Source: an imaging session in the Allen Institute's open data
# A flashed picture sets a standing level of inhibitory activity in the visual cortex of an idle mouse

For an hour, this mouse was supposed to report changes in a stream of flashed photographs. It mostly did not. It sat, fidgeted, ran in two spells and answered about one change in twenty. The inhibitory neurons of its primary visual cortex nevertheless followed the pictures closely, and in an unexpected way. Only 5% of them pulsed strongly with the average flash. Most instead settled at a level that depended on which picture was being repeated, and they held that level while the screen was blank between flashes.

They also largely agreed with one another. One picture held most of the network high, from just under the surface to a third of a millimetre down, and another held it low. The gap between those two pictures was about as large as the gap between running and sitting still. On top of this, the mouse's restlessness shifted activity between two sets of cells, one of which needed more than ten seconds of stillness to reach full strength.

## The circuit and the experiment

Inhibitory neurons release GABA and control when, and how strongly, the excitatory cells around them fire. Other work has sorted them into families. Parvalbumin cells mainly inhibit cell bodies. Somatostatin cells inhibit dendrites and other inhibitory cells. VIP cells mainly inhibit somatostatin cells. Neurogliaform cells and their relatives, common in the outermost layer, supply slow and diffuse inhibition.

In this six-month-old male, the calcium indicator jGCaMP8s was expressed in inhibitory neurons regardless of family. The recording covers 569 cells in eight planes, 36 to 326 µm deep, beneath one patch of cortex 400 µm wide. That spans roughly layer 1 to the bottom of layer 2/3. Each plane was imaged about 9.5 times a second. The cells' families are not known, so every family name attached to a group below is a guess.

One of eight natural pictures appeared for a quarter of a second, followed by half a second of blank grey. It repeated, typically for nine seconds, until another replaced it. Licking just after a change earned water. Five minutes of blank screen came before and after the task, and a 30-second film then played ten times.

The session belongs to a late stage of training, so the pictures were presumably familiar. Yet after five free rewards the mouse caught only 18 of 327 changes (5.5%), and it started licking after 2.7% of unchanged flashes. It ran for 11% of the hour. This is essentially a cortex watching without working.

Activity is given as the percentage by which a cell's fluorescence exceeds its baseline, and differences are given in percentage points. "Still" means no licking and no detectable movement of the running wheel.

## 1. Most cells share one favourite picture

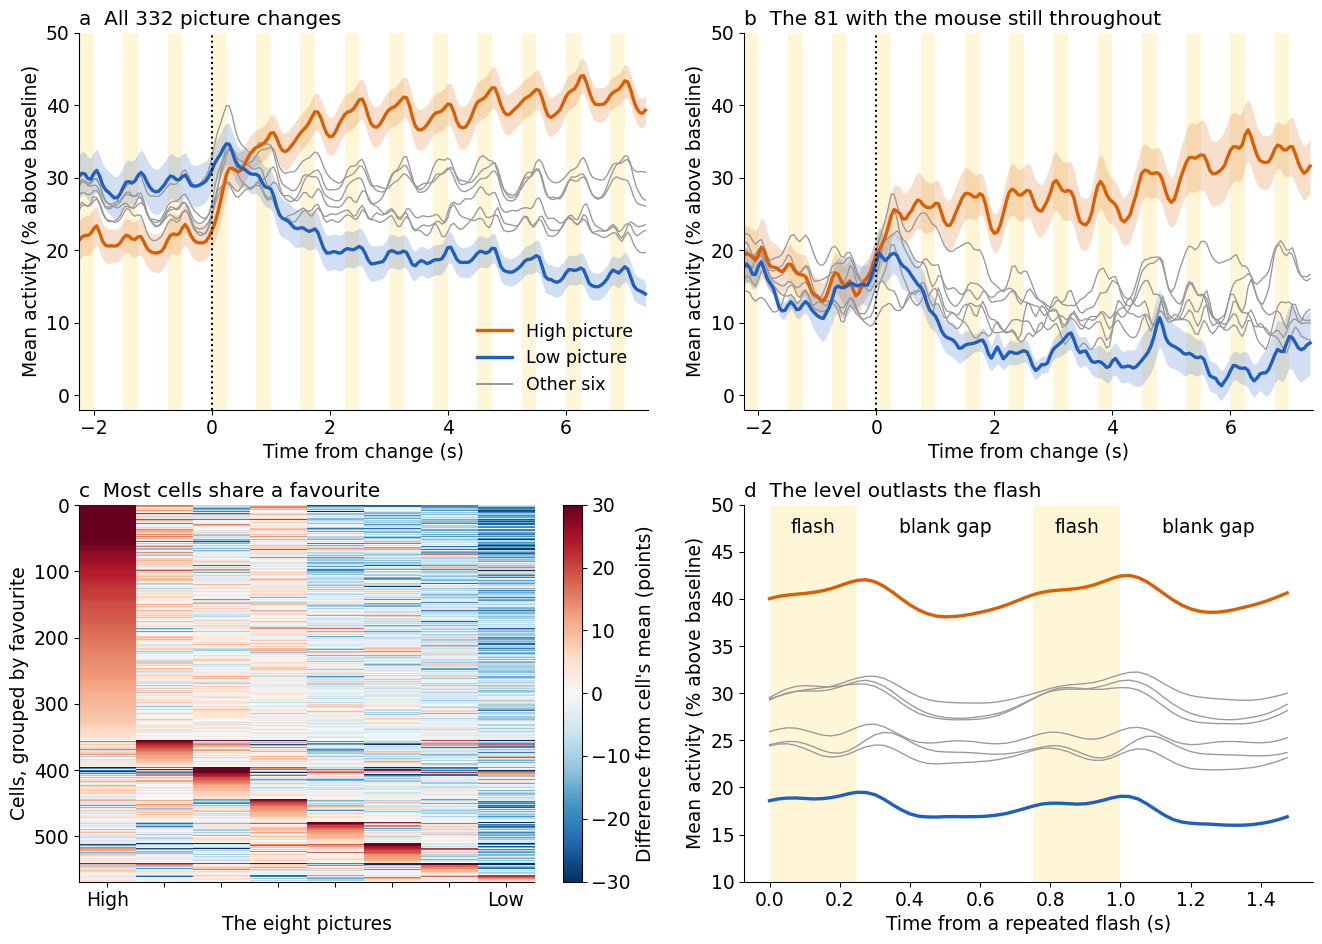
Between about two and seven seconds after a change, the average cell stood at 40% for one picture, here called the high picture, and at 18% for another, the low picture. The other six gave 24% to 30% (panel a; yellow bands are flashes). This 22-point spread is about six times the ripple that each flash produced in the population. Running, compared with stillness, was worth 24 points.

The high picture was the favourite of 355 cells (62%), and the low picture was the weakest for 296 (panel c). The cells fluctuate together, so chance alone would typically give some picture 39% of them, but the same picture won in both half hours. In all, 378 cells were significantly more active with the high picture than with the low one, and only 19 showed the reverse. The majority pattern held for 48% to 75% of the cells in every plane. The spread was 21 points in the first half hour and 22 in the second, although late in the session another picture sank slightly below the low one.

An obvious suspicion is that one picture simply roused the mouse. But the mouse moved no more for one picture than for another. When it stayed still throughout, the two levels were 29% and 5%, on ten and eight trials (panel b). How much a cell gained from the high picture was also unrelated to how much it gained from running (correlation 0.01). Even cells that running suppressed were raised by it, 50 out of 55. Arousal without movement remains possible, because no pupil measurement was available. During running the spread was only 9 points and the high picture no longer stood out, though this rests on about five trials per picture.

The surrounding mesh of inhibitory fibres carried the same signal, but cell bodies gained twice as much light as their surroundings. The cells were therefore not just picking up background glow.

The likely cause is shared input. Inhibitory cells pool excitation from many neighbours, and all the cells in this patch look at about the same part of the screen. Whatever a picture contains at that spot could move them together. The pictures themselves were not available, so the responsible feature is unknown.

## 2. The level survives the blank between flashes

The screen was blank for two thirds of every cycle, and the difference between pictures barely registered it (panel d). The high and low pictures were 23 points apart just after a flash and 22 points apart at the end of the gap. From the pattern across cells in the last moments of the gap, the picture could be identified on 99% of held-out repeats, against a chance rate of 12.5%. The mean level alone, which also swings with movement, gave only 17%.

Most of the difference built up over three or four flashes. In the longest runs of one picture it was undiminished after 15 seconds. Once the picture was replaced, its trace fell from 19 points to 11, then 5, then 1 over successive flashes.

Calcium signals outlast spikes, and that alone could make a picture identifiable during the gap. Two observations suggest that more is involved. The signal lost over 40% per flash cycle once the picture was replaced, yet only 4% across an ordinary gap. Activity also rose late in the gap, which passive fading cannot produce. It did so in 235 cells (41%), typically by two or three points, and the population's rise was steepest with the high picture. These cells probably keep receiving picture-dependent drive while nothing is on the screen, although only recordings of spikes could settle this.

VIP cells are known to ramp up between flashes of familiar pictures in this task (Garrett and colleagues, 2020, eLife). Here the activity between flashes depends on the picture and involves a majority of all the inhibitory cells. It need not be a memory that the animal uses, and this mouse was hardly using it. Slow adaptation in the cells' inputs, or an aftereffect inherited from the retina or thalamus, could produce it.

## 3. The common preference is stable, and minority preferences less so

The standing level depended significantly on the picture in 438 cells. Their profiles across the eight pictures matched well between the two half hours, with a median correlation of 0.82. Random halves of the trials, which leave no room for drift, did little better at 0.84.

Of the 232 cells that began by favouring the high picture, 95% still did in the second half. Of the 206 that began with another favourite, only 37% kept it. That contrast partly reflects the high picture's wider lead late in the session: looking back from the second half, the figures were 74% and 54%. Minority favourites held in only 47% of cells even between random halves, so most of the switching is noise between near ties.

The cells were not copies of one another. The common profile accounted for a little over half of the repeatable tuning, and the rest differed from cell to cell. Patterns from the first half hour identified the picture on 98% of repeats in the second. A plausible arrangement is that each cell receives a large common input plus a smaller sample of its own.

## 4. A mostly superficial minority comes on slowly when the mouse stops moving

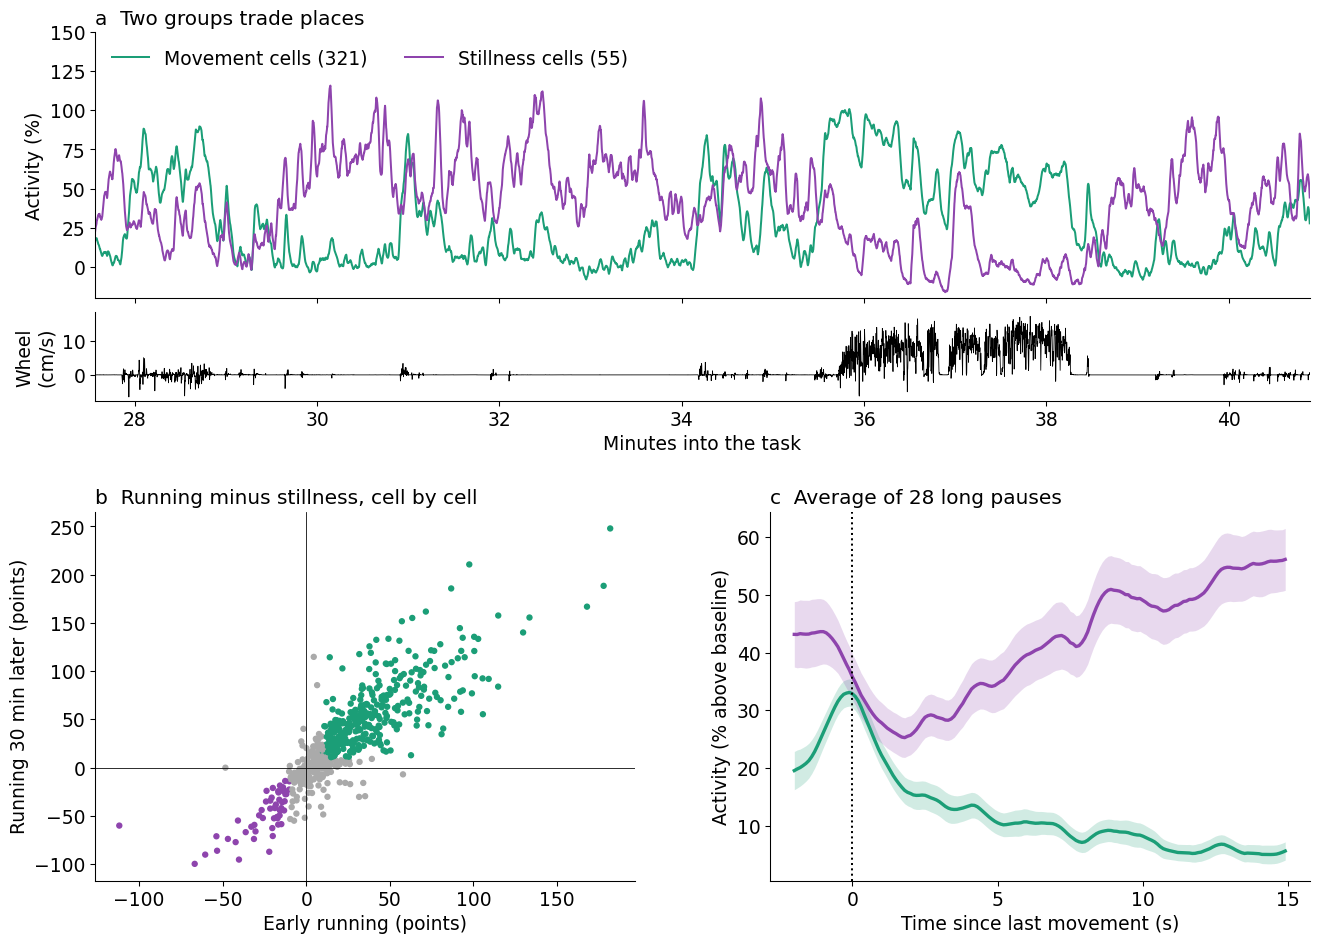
Running raised 321 cells by at least 10 points in both of its spells, half an hour apart, and lowered 55 by as much. Call them movement cells and stillness cells. They are the two sides of a continuum, but each cell kept its place on it (correlation 0.85 between spells, panel b).

Movement cells did not need locomotion. They averaged 8% in stillness, 46% during fidgets and licks, and 56% during running. The recent history of all movements predicted 48% of the variation in the population's mean activity in held-out stretches, whereas that of running alone predicted 7% and the pictures 10%. In this sedentary mouse, fidgets and licks accounted for more of the network's swings than either.

Stillness cells averaged 13% during running and 50% in stillness, and they recovered slowly. In 28 pauses lasting at least 15 seconds, they climbed from 28% in the first few seconds to 54% by 12 to 15 seconds (panel c). They rose in 24 of those pauses, while movement cells sank from 16% to 6%. Their suppression was real: 50 of the 55 dimmed during running even as the tissue around them brightened. They made up 18% of the cells at 77 and 118 µm, near the border of layers 1 and 2, and 6% elsewhere, with a second peak of 12% in the deepest plane. Movement cells grew more common with depth, from 34% in the top plane to 81% at 276 µm, before dropping to about half in the deepest.

The two groups were not a simple seesaw. Over tens of seconds they moved oppositely (correlation −0.35), but from second to second they moved together (+0.45). Stillness cells also appeared to build up before a movement. Time already spent resting can explain that: late in a pause, their level was about the same whether or not a movement was imminent.

Fast shared excitation combined with a slow chemical signal of opposite sign in the two groups would explain this. Bugeon and colleagues (2022, Nature) found that inhibitory types in this area differ in state preference in line with their acetylcholine receptors. Putative parvalbumin basket cells, some neurogliaform cells and a layer 1 type of VIP cell preferred rest. The stillness cells may be among these, recovering as neuromodulator levels fall after each movement.

## 5. A few mostly deep cells follow every flash, and a change recruits many more

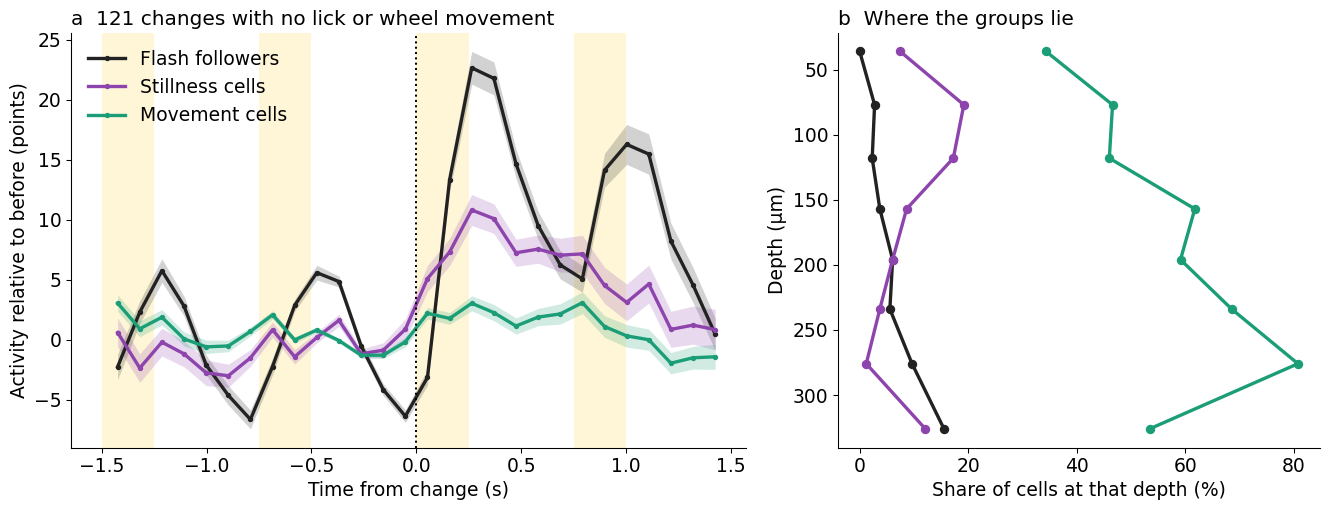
Only 31 cells rose by more than 10 points with the average repeated flash, though 54 did so for their best picture. The 31 flash followers averaged 16 points, while the median cell managed less than one. They made up 12% of the two deepest planes and 2% of the top three, and none lay in the topmost (panel b). They also stood apart in their tastes. Only three responded best to the high picture, while 14 preferred one particular other picture. Most were movement cells as well, and their flash response grew from 11 points in stillness to 27 during running.

Somatostatin cells are a reasonable guess, since running is known to increase their responses to large stimuli (Dipoppa and colleagues, 2018, Neuron). The followers' scarcity should be read cautiously, because cells with slow calcium signals would blur rapid pulses.

A new picture reached further into the network, even on the 121 changes around which the mouse neither licked nor moved the wheel (panel a). Measured from just before each flash, the followers' response grew from 11 points on the preceding flash to 26. Stillness cells went from 1 point to 8, and movement cells from nothing to 2.5. On these trials 116 cells responded significantly more to the change, and one responded less. The population's extra response was no larger on the 18 changes that the mouse answered than on the rest, though so few hits could hide a modest difference.

The change signal therefore needs no action, and its presence does not ensure one. The probable mechanism is adaptation: synapses carrying the repeated picture weaken, and a new picture arrives through fresh ones. A model built on such synaptic depression fitted behaviour and neural activity in this task better than one built on persistent firing (Hu and colleagues, 2021, PLoS Computational Biology).

## 6. Over a third of the cells are quieter with pictures than without

The standing levels look different when set against a screen that stays blank. From here on, activity is measured against one fixed baseline for the whole session. With the mouse still, 211 cells (37%) were at least 10 points more active in both blank periods than during the flashes. Only 78 were consistently less active, including about half of the flash followers and half of the stillness cells.

The population of the still mouse stood at 27% on the first blank screen and 39% on the second. Seven of the pictures held it between 11% and 21%. The high picture, at 34%, fell within the blank-screen range. It may thus be the one picture that fails to suppress the network, rather than one that excites it. But there were only two blank periods, the first with under a minute of stillness, and their pattern resembled arousal. Cells that gained most from running tended to gain most from the blank screen (correlation 0.52), and the stillness cells' activity halved. A more alert mouse could therefore explain part of the difference.

If the pictures do suppress, one guess follows from known physiology. VIP cells prefer low contrast, and somatostatin cells have the complementary preference (Millman and colleagues, 2020, eLife). The high picture might be nearly featureless where this patch looks, while the others recruit suppression. The simplest version of that idea, in which the flash followers do the suppressing, finds no support here. Pictures that drove the followers harder did not leave the other cells lower (correlation +0.40 across eight pictures, not significant). Any suppression may come from cells that were not imaged, or from a withdrawal of excitation.

## 7. Some of the strangest cells lie near the surface

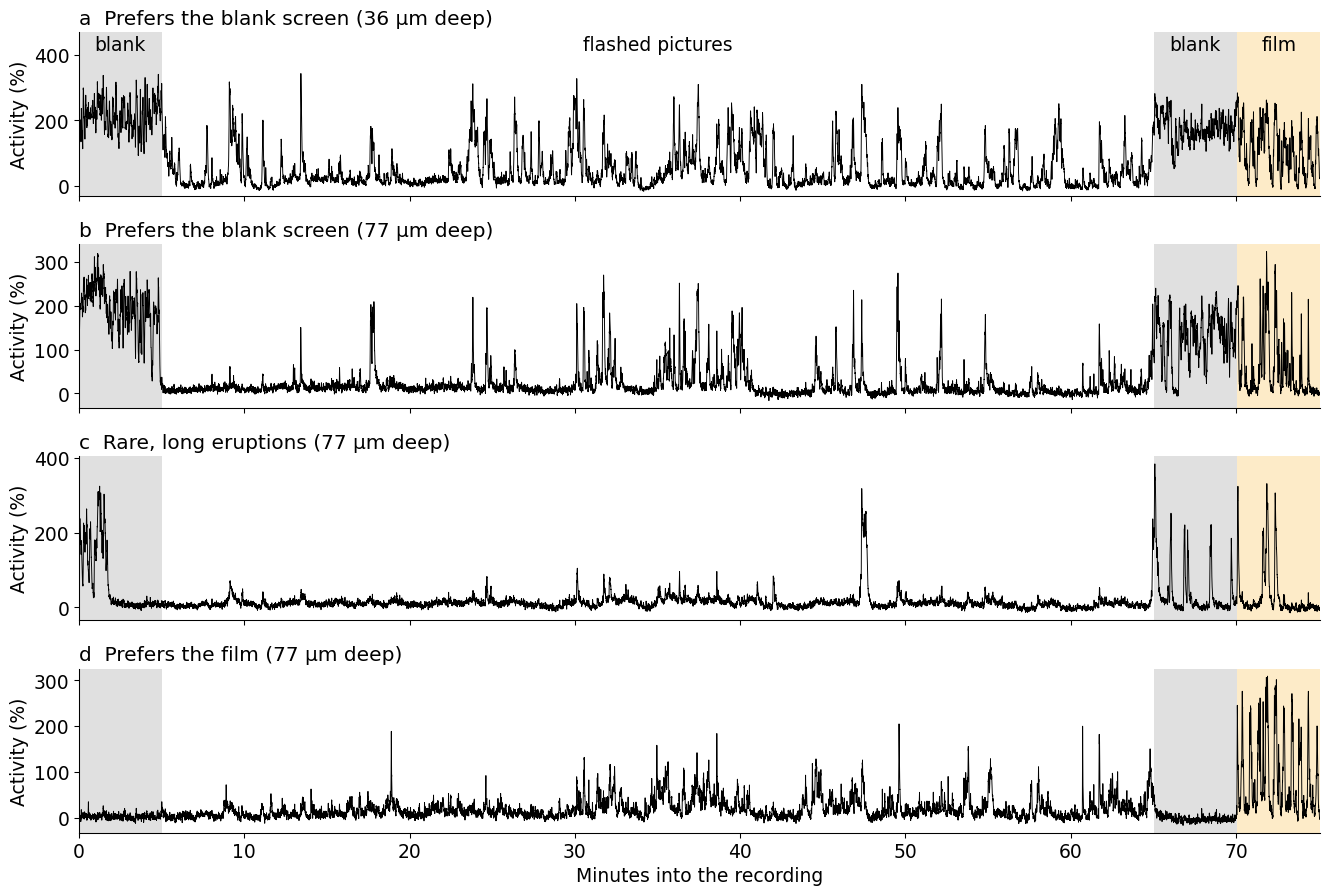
In 39 cells, the blank screen beat the flashes by more than 50 points both times. Such cells made up about a sixth of the top plane and 5% of the rest. One of them, at 36 µm, averaged 214% and 176% in the two blank periods and 46% during the task (panel a). Another, at 77 µm, went from 194% to 21% and back to 125% (panel b). Both broke through in bursts during the task, most often with the high picture. Because layer 1 holds the upper dendrites of excitatory cells, their silence could leave those dendrites more open to input while pictures are showing.

A third cell was active in the first two minutes, then stayed nearly silent until, 47 minutes into the recording, it erupted for 22 seconds and reached about 320% (panel c). That moment was also the largest surge of the whole population during the task. The cell erupted again seconds before the task ended, and repeatedly afterwards. Neurogliaform cells can fire prolonged barrages after strong excitation (Suzuki and colleagues, 2014, Frontiers in Cellular Neuroscience), but the resemblance is only suggestive.

A fourth averaged 19% during the pictures, with occasional bursts, and fell silent on the blank screen, then reached 200% or more on all ten showings of the film (panel d). It may prefer motion, or a feature that the eight pictures lacked. More generally, 78% of the cells followed the film repeatably, so weak pulsing with the flashes did not mean weak vision.

## What this adds up to

In this patch of one mouse, inhibitory activity ran on three clocks. A small, mostly deep group marked each flash within a fraction of a second. The majority settled over two or three seconds at a level set by the current picture. Over ten seconds and more, movement and rest determined which cells were most active. If calcium tracks GABA release, each flash reached a circuit already under inhibition set by the flashes before it, though some of that inhibition falls on other inhibitory cells. Whether the standing level comes from training, from disengagement or from the part of each picture this patch happened to see cannot be told from one session.

